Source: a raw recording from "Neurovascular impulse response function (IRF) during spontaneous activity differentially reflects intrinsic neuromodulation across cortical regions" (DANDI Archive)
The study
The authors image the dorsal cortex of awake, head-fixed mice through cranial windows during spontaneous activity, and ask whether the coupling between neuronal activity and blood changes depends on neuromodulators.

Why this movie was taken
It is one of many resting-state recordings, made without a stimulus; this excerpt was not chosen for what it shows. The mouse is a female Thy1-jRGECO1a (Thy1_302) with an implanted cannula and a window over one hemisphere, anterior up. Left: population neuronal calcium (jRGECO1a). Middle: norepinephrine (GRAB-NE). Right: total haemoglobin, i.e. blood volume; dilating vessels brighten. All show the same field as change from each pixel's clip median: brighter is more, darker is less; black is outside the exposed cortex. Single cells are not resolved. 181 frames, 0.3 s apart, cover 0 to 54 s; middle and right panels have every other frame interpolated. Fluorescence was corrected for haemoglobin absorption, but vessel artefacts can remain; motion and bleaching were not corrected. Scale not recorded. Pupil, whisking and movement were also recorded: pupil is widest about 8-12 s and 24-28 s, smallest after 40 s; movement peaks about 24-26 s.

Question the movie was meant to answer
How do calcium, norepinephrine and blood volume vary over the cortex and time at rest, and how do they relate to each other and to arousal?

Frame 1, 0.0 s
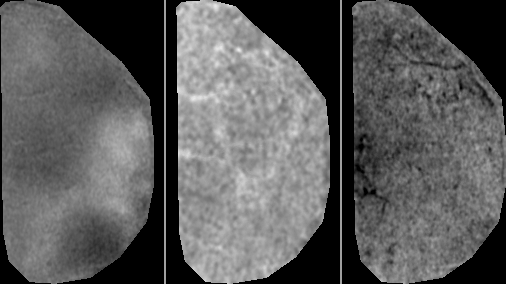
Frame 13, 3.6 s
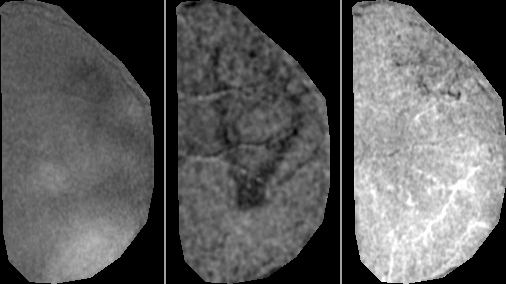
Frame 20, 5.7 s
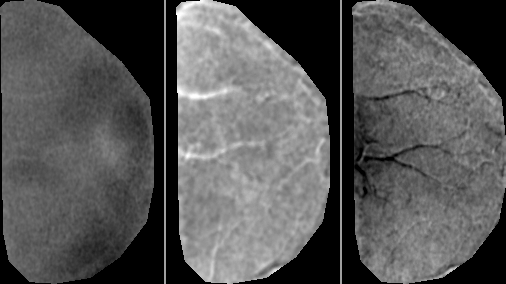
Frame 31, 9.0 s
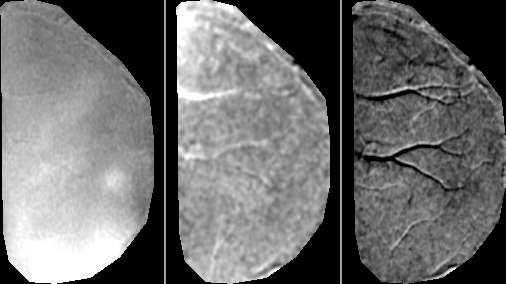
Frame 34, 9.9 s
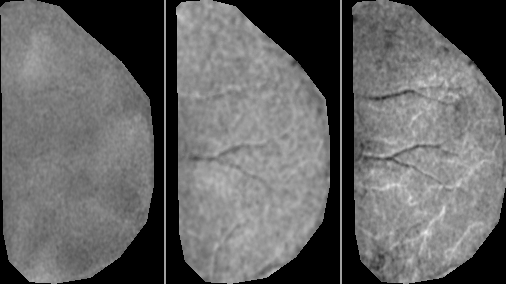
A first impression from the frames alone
Lateral bursts recur with deep silence of one fixed posterolateral territory, as if the two areas were antagonistic. Seen: when lateral or posterolateral foci are active at 0.0, 13.2, 18.3, 19.8, 41.4, 43.2, 46.2 and 51.3 s, the same rounded posterolateral patch is among the darkest cortex. At 1.5 s the relation is reversed: lateral cortex is deeply quiet while posterior cortex is active. The patch has a fairly sharp edge and the same position each time, which suggests a cortical area switching as a unit. Inference: this could be cross-modal suppression, shared thalamic or callosal gating, or alternation of whisker-driven and visual states. The notes report these silences one at a time but not the pairing. Counterexamples exist: at 9.0 s a lateral focus accompanies a posterior surge, and at 23.1 s both areas are quiet.

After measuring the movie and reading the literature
Back-of-cortex lulls accompany some side-cortex bursts
In resting mice, a patch at the back outer corner of the cortex (probably visual) is often relatively quiet when a spot at the side (probably touch cortex) lights up, but the two areas mostly rise and fall together, so this is a modest bias and not an on-off switch.

The tests that would show one area silencing the other (sensory maps, whisking-aligned events, silencing) could not be run, and the simplest test came out against it. In raw calcium the lateral region and the posterolateral patch rise and fall together in all five movies (r=0.18 to 0.69). At the strongest raw lateral peaks of this clip the patch is below its median in only 4 of 17.

The picture the first reader described is nevertheless there. At 8 of 8 cited times the patch lies in the darkest 2-8% of the window while the lateral region is near its brightest, and the reversal and counterexamples hold. In 38 of 63 dark-patch frames lateral activity is near maximal, against about 24 by chance shift; in 25 it is not. The place recurs, but the dark centroid wanders, and the sharp edge is partly display clipping.

Once the rest of the cortex is regressed out, a modest opposition appears: r=-0.32, beyond every shift, equal in both halves and unchanged by stripping the edge. It explains about a tenth of the residual variance. At focal lateral events, chosen without reference to the rest, the patch falls by 0.80% and is below its median in 15 of 21.

Across the other movies the residual opposition is present in 3 of 4 (5 of 6 hemifields) and missing in another resting movie of the same mouse. The absolute fall repeats in only 1 of 6 hemifields, and in 3 of 6 the patch rises at focal lateral events. These are two mice. The size also depends on how lateral activity is summarised: lateral means gave little or nothing in several fields.

The patch is not a special partner. Lateral residual activity goes with frontal midline cortex and against posterior cortex as a whole; in five of seven hemifields the patch is only moderately negative. It stands out because its variance is largest, and it is bright nearly as often as dark.

The best account is a broad sensorimotor-against-posterior mode on top of shared, pupil-linked changes. Regression and within-frame ranking both favour such a result and may account for part of it; they do not readily explain the absolute falls in two hemifields. The nearest opened paper reports this axis after global-signal regression in anaesthetised but not awake mice, so what is left as new is a weak awake form. Two likely closer papers and the source paper could not be read (12, 16, 29). Area names and mechanism are inferred.

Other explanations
1. Cross-modal suppression of visual by somatosensory cortex (about 8%). For: dip at lag 0 and +0.3 s, none at -0.3 s; absolute at focal events in 2 of 7 hemifields. Against: patch rises at focal events in 3 of 7; absent in 817; posteromedial cortex equally negative; no perturbation; 0.3 s sampling gives no direction.
2. Produced by processing (about 14% as the whole account). Regressing out a common signal tends to make distinct areas negative, and ranking within a frame makes something else brightest when the patch is darkest. Events chosen on the residual also favour moments when the rest is low (rest -0.23% in main). Against: 817 does not go significantly negative under the same treatment, and main's focal events, chosen inside the lateral region with rest unchanged (+0.05%), still show a fall.
3. Whisking against visual states: not testable with 2 s means; at that scale the patch rises with whisking (r=0.75), contrary to the idea.
4. Edge, motion or vessels (about 2% for main): residual r unchanged after edge stripping (-0.32). A concern in the blockade movie, where variance hugs the window edge.
5. Chance or excerpt (about 1%): one 54 s clip, but both halves agree.

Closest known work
Nearest opened: PMC5648115 (passages). GCaMP mice; after global-signal regression, 0.4-4 Hz anaesthetised maps show anticorrelation between anterior (cingulate, motor, somatosensory) and posterior (retrosplenial, parietal, visual, auditory) cortex. Same: axis and regression. Differs: reported as not present in awake mice, while a weak form is present in 4 of 5 awake clips here. What is left as new is only that weak awake form and its link to brief lateral foci.
PMC7869084 (passages): mouse fMRI quasiperiodic patterns, default-mode-like/sensory networks against a lateral cortical network. Differs: slow BOLD, light anaesthesia.
PMC5883328 (opening part): arousal affects V1 and barrel cortex differently (voltage). Differs: barrel cortex hyperpolarises; no burst-lull pairing.
PMC5401891 (passages): somatosensory-to-visual and visual-to-motor waves under anaesthesia; both areas recruited.
PMC11177117 (passages): a similar widefield imaging method; no such result in the passages read.
PMC3928052, PMC6596702: not open; titles (a check reference list) on alternation between motifs and cycling between modules suggest they may be closer precedents.

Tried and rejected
- Tests needed but not possible: atlas or sensory map, event-aligned whisking, full 10 Hz recordings, silencing one area. The cross-modal cause is therefore untested.
- Masks in checks included black surround for main and mouse 332 (rounding after scaling), which raised the percentile floor in checks. All key tests were rerun with true masks.
- Correction to my earlier draft: the patch value of 0.06 at foci (surrogate 0.13±0.39, not low) came from the centre-surround detector, which is partly circular because its surround can include the patch. The in-region focality measure gave -0.80%.
- Early tests weaker: lateral-mean partial r -0.22; patch lulls not more often with centre-surround foci (54% above median; a check, top-20% focus within one frame 48% against 45±7%).
- A check gave partial +0.05 in 817 and a check only -0.08 to -0.10 in three of four mouse 332 hemifields with lateral means; the later 90th-percentile lateral measure is more favourable, so the size depends on definition.
- Injected drop of 1.1% was detected in raw values, 0.5% not clearly.
- No >1 Hz rhythm found; 3.3 Hz sampling limits this.

